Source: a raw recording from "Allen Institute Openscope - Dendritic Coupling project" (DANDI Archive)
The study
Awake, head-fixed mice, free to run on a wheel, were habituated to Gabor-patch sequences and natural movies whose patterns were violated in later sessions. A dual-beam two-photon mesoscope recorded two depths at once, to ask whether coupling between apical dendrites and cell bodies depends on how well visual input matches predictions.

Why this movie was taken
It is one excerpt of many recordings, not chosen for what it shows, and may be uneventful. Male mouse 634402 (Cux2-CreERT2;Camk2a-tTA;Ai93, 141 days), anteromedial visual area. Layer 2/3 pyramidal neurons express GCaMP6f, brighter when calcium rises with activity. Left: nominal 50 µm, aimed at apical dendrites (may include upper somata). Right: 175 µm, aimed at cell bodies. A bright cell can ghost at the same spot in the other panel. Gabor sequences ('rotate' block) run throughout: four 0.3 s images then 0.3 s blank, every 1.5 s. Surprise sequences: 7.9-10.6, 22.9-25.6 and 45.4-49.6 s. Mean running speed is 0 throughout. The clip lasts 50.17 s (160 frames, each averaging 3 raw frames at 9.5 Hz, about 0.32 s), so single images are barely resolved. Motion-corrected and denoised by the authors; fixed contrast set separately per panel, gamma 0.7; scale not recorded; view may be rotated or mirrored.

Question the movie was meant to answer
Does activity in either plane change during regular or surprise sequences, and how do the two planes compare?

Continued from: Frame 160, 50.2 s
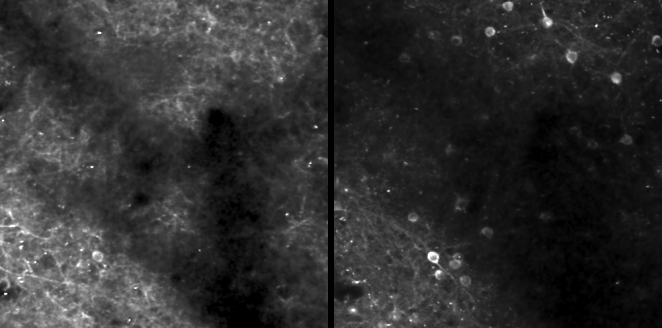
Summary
Layer 2/3 pyramidal neurons collect mainly local and feedforward input near the soma, while their layer 1 tufts are known from other work to receive feedback, so comparing the two could signal a prediction mismatch. Here, in a stationary mouse, GCaMP6f reported sparse, brief events on a mostly steady background, and many of the active structures fired more than once. In the deep plane, a structure near the bottom edge flared at 2.5 and 25.9 s, a ring-shaped soma fired at 12.0 and 18.9 s, and the neuron with the thick, probably apical, process burst at 12.0 and, with its dendrites, at 29.0 s. In the shallow plane, one dendrite fired at 7.3 and 48.6 s, and the thin upper-corner dendrite at 12.0, 18.9 and 47.0 s. Most signals fell within about a second, often leaving a slower tail, as calcium clearance and sensor unbinding would produce. The brightest soma changed only slightly, at 41.0 s, and its saturated core could hide more. Slow clarity changes, as around 10-17 and 37-45 s, were probably depth drift.

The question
This movie answers the question only partly. Individual structures changed in both planes during regular sequences (for example 2.5, 6.6, 7.3, 12.0, 18.9, 29.0 and 35.7 s) and surprise sequences (23.7-25.9 and 47.0-48.6 s). Neither plane showed a strong population response, and active area did not differ reliably between surprise and regular sequences. The shallow neuropil rose by 1-2% at 27.4-29.3 s, after one block, and near 47 s, within another, but this may include movement or scattered light. The first surprise block evoked no clear new transient (7.9-10.6 s). At least five structures fired in both conditions, so they did not require a violation. Visible deep events involved somata or branching structures, shallow ones mostly short dendritic stretches. Many shallow spots, as at 17.4 and 29.0 s, matched stronger deep signals and are probably ghosts. One shallow dendrite and a distant edge-cut deep soma were active together three times, which is suggestive, but coupling was not demonstrated. Three short blocks and 0.32 s sampling could hide weak or image-locked responses.

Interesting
1. The upper-corner dendrite, and short shallow processes on its side, fired at 12.0, 18.9 and 47.0 s, and each time a soma cut by the deep field's edge rose in the same frame or the next. They may be tuft and soma of one neuron, or separate cells with shared input. In layer 5 of primary visual cortex almost all tuft events also appear in the soma [PMC6974354]. I am confident of the timing, not of the connection, and I picked the pair after seeing it. Tracing the branch, and testing the pair across the full session, would decide.

2. The deep ring-shaped soma fired only at 12.0 and 18.9 s, both times with that dendrite, but stayed silent at 47.0 s during the surprise block. Shared visual or arousal-related input, or chance, could explain this. The two regular events fell at different points of the 1.5 s cycle, so one image is an unlikely trigger. Event coincidence across the session, compared with shuffled times and with pupil size, would test it.

3. The deep structure near the bottom edge fired twice with the same outline, once in regular sequences and once at the end of a surprise block. It is probably a soma slightly out of focus with its proximal dendrites, though a branch point is possible. A z-stack would identify it, and trial-aligned traces would test its tuning.

